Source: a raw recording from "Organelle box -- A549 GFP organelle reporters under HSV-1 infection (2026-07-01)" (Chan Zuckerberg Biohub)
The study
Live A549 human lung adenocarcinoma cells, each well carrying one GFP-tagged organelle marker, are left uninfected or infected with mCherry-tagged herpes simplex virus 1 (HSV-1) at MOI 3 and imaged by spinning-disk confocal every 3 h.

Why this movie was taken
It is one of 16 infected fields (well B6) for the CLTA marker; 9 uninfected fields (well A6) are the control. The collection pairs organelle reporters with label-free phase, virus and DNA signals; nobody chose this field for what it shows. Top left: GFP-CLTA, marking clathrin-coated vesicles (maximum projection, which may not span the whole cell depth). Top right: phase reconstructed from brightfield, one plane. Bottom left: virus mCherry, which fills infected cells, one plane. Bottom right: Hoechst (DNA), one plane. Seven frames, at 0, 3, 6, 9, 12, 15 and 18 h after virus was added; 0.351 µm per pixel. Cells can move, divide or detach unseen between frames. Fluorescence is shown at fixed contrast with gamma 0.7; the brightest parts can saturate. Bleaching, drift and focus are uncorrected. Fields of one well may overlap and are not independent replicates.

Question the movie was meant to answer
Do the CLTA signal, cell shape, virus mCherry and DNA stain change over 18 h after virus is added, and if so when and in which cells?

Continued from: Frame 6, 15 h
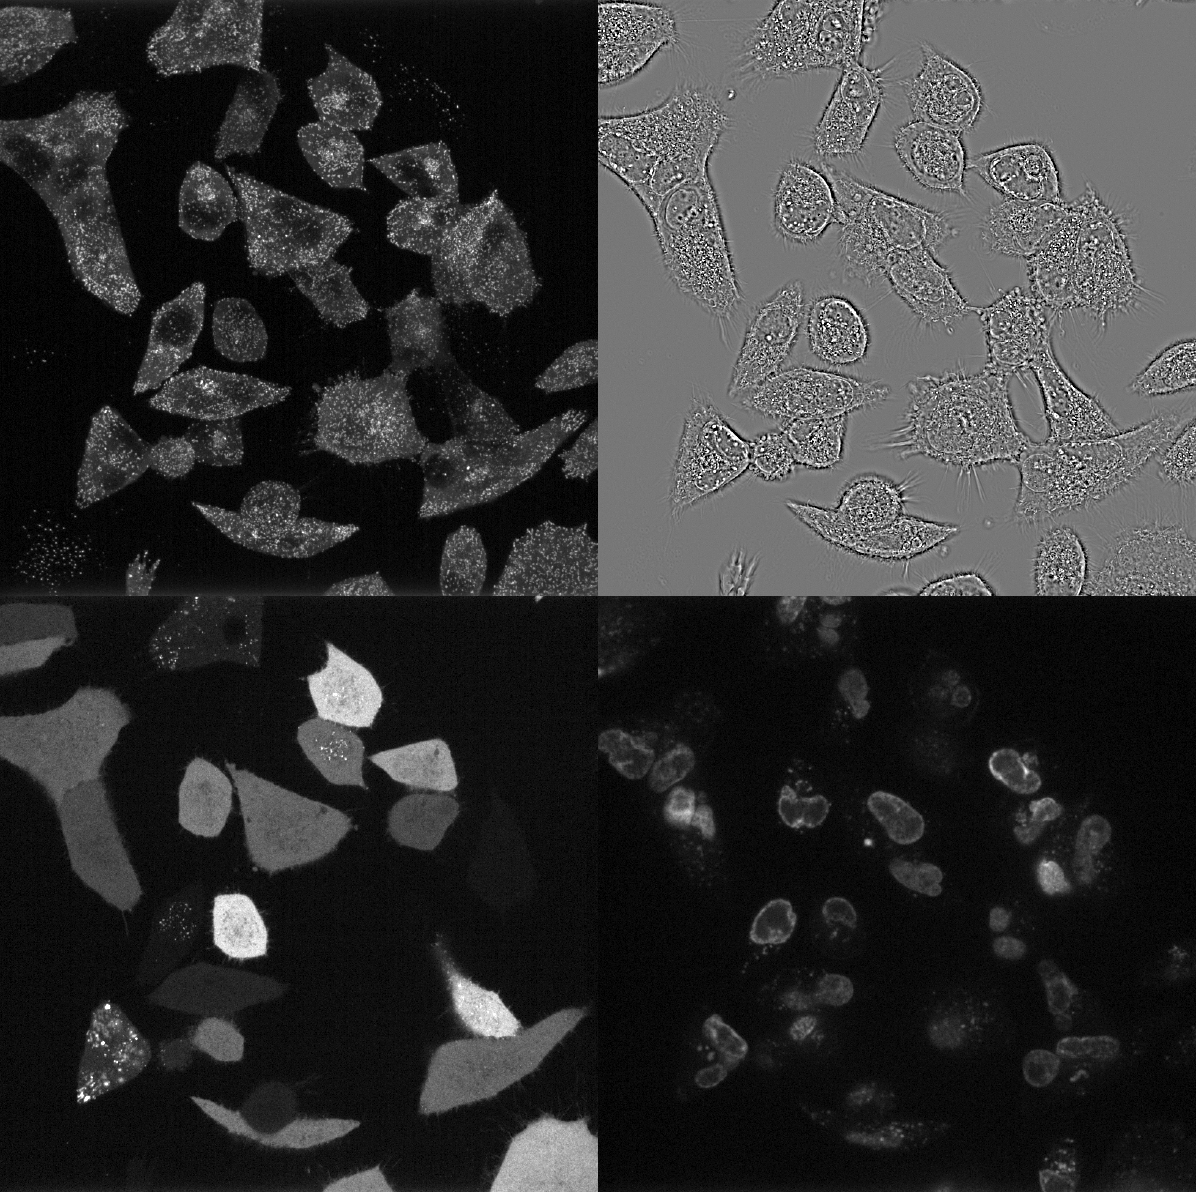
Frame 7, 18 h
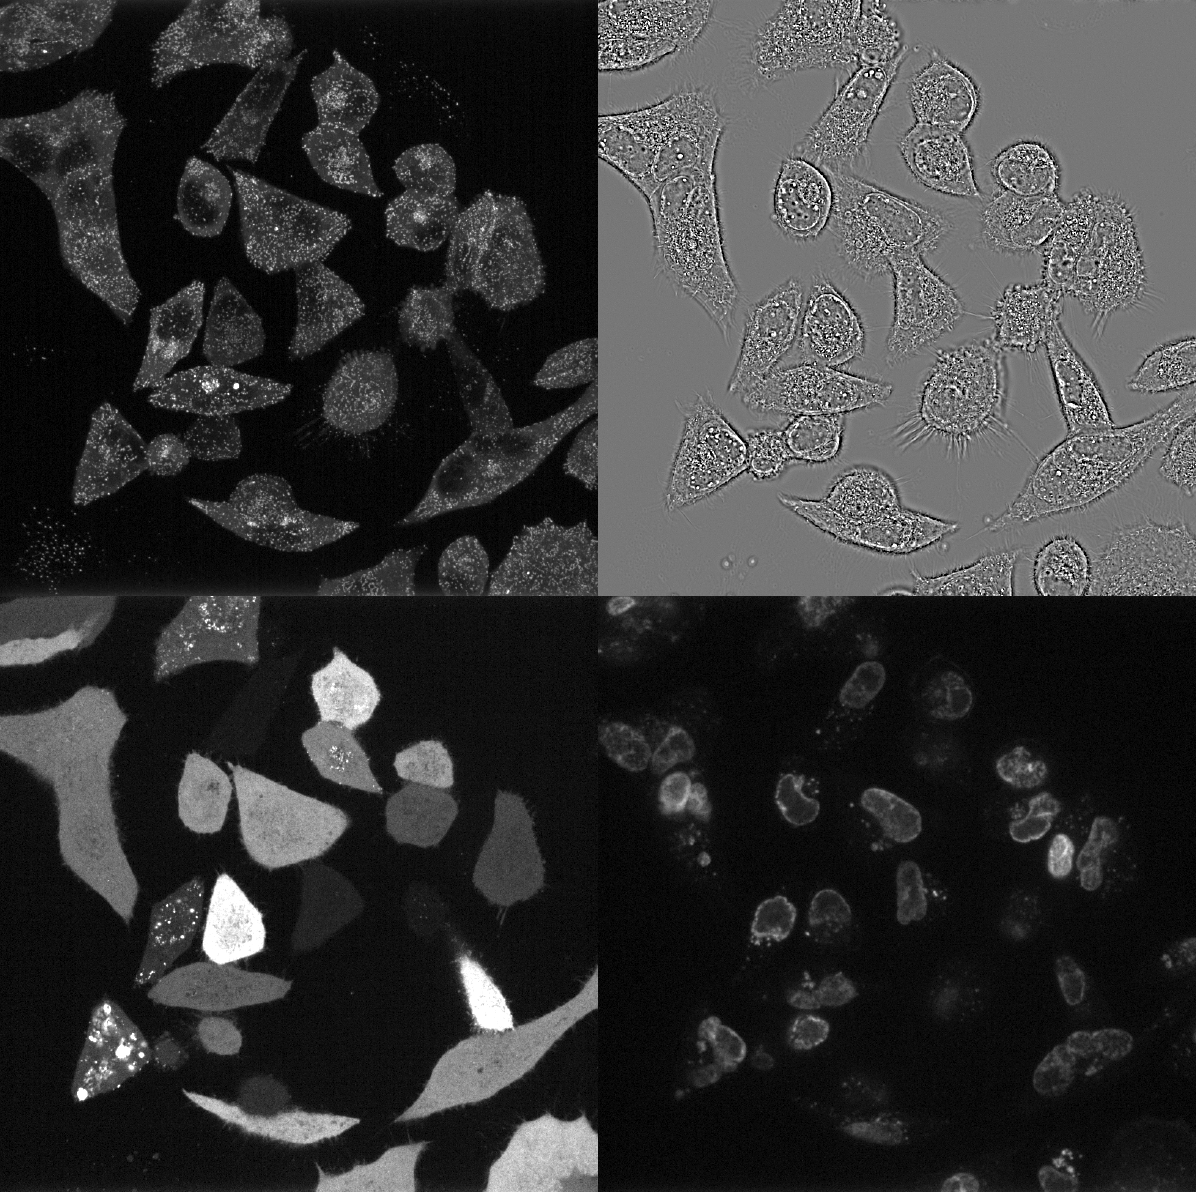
Infection is still advancing unevenly: the early-rounded and narrow lower cells reach or approach mCherry saturation, the tall spiky cell at the island's right has risen from barely detectable to moderate, and several previously negative cells show faint signal. About 84% of the cell area is now positive. The late cells could be slow primary infections or secondary spread. Strongly positive cells retain mCherry, so their membranes have probably not ruptured.

Shape and expression remain loosely coupled. The largest spiky cell has rounded up, leaving retraction fibres, without clear mCherry, while the bright early-rounded cell has become angular, so its rounding was not terminal. The triangular cell has rounded at roughly steady mCherry. Uninfected fields are nearly confluent by now and still contain mitotic cells, so the overall retraction is specific to the infected well.

mCherry bodies have enlarged in the lower-left and spindle cells. In the latter they now reach the cell tip, weakening a purely nuclear-assembly reading and favouring endosomal, lysosomal or aggregate accumulation. Clathrin puncta persist, and the clusters of the triangular and oval cells are now less distinct. The lens-shaped cell instead has gained two bright clathrin bodies about 2 µm across as its mCherry rose, possibly remodelled endosomal or Golgi membranes. Rimmed chromatin is widespread: rims are typically about 1.4 times as bright as cores, against about 1.0-1.1 in uninfected nuclei, which supports replication compartments as the cause.

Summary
Clathrin coats pits at the plasma membrane and sorts cargo at the Golgi and endosomes. HSV-1 replicates in the nucleus and, in other work, borrows those Golgi and endosomal membranes for its final envelope. At 0 h the cells form a cohesive, spread island with scattered CLTA puncta and juxtanuclear clusters. One cell, apparently entering mitosis, has separated its chromatin by 3 h and later appears binucleate.

By 6 h many cells have retracted, while only the border cell has a clear, weak mCherry signal and two others a trace. Expression becomes obvious in a few cells at 9 h, strengthens at 12 h and reaches most cells by 15–18 h, with some saturating. Its uneven onset probably reflects different genome doses, activation times or secondary spread. Cells separate, leaving retraction fibres, but some later become angular rather than steadily rounding. Clathrin puncta persist while juxtanuclear clusters change variably. By 15–18 h many nuclei show rimmed, hollow-looking chromatin, with a first hint at 12 h, consistent with replication compartments.

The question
MCherry clearly changes: none at 0–3 h, barely detectable in up to three cells at 6 h, about 12% of the cell area positive at 9 h, 46% at 12 h, 70% at 15 h and 84% at 18 h. Shape also changes: cell cover falls from 80% at 3 h to 50% by 12 h. Two other infected fields behave alike, whereas three uninfected fields fill to 94–100% and keep dividing, so retraction goes with infection of the well. It also affects mCherry-negative cells, which may be infected below detection or responding to neighbours. CLTA shows no uniform response: puncta persist, some clusters loosen, and one lens-shaped cell gains large bright bodies at 18 h. Chromatin rims appear in strongly and weakly positive cells and are not typical of uninfected fields, so they are probably an infection effect. Hoechst also dims, by about 45% here, but by 35–58% in uninfected fields, so dimming is not evidence of infection. The controls come from a different well.

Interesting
1. Patches of CLTA puncta lie on cell-free substrate beyond the island at 0 h. In the clearest patch about half of them are still in place at 18 h, so it thins but persists. When the dividing cell elongates and shifts at 6–9 h it leaves a similar fainter patch, which has almost vanished by 12 h. Both are probably material left by departed cells; the durable ones could derive from flat clathrin lattices, which in other work are long-lived and carry integrin αvβ5 (PMC10225744). Integrin αvβ5 staining and a membrane dye would test this.

2. Two adjoining domains at the left edge, the lower one holding the binucleate cell's nuclei, differ in mCherry at 12 h (lower about a third of upper) and at 15 h (about two thirds, with a sharp step between them). By 18 h the step is gone and the lower reaches about nine tenths of the upper, over several nuclei. Viral glycoprotein-driven fusion could mix their cytoplasm; the dimmer cell catching up is also possible. Confidence is low. A membrane marker and photobleaching across the boundary would decide.

3. Lower-left and spindle cells accumulate enlarging mCherry bodies at 15–18 h, while the lens-shaped cell gains clathrin bodies about 2 µm across with no mCherry enrichment. This suggests separate compartments, perhaps lysosomes or aggregates versus remodelled endosomes or Golgi. The partner of the upper rounded cell is an exception, with mCherry puncta overlapping its central clathrin cluster. Confidence is moderate for the difference and low for identity. LAMP1, EEA1, TGN46 and capsid staining, with electron microscopy, would test it.

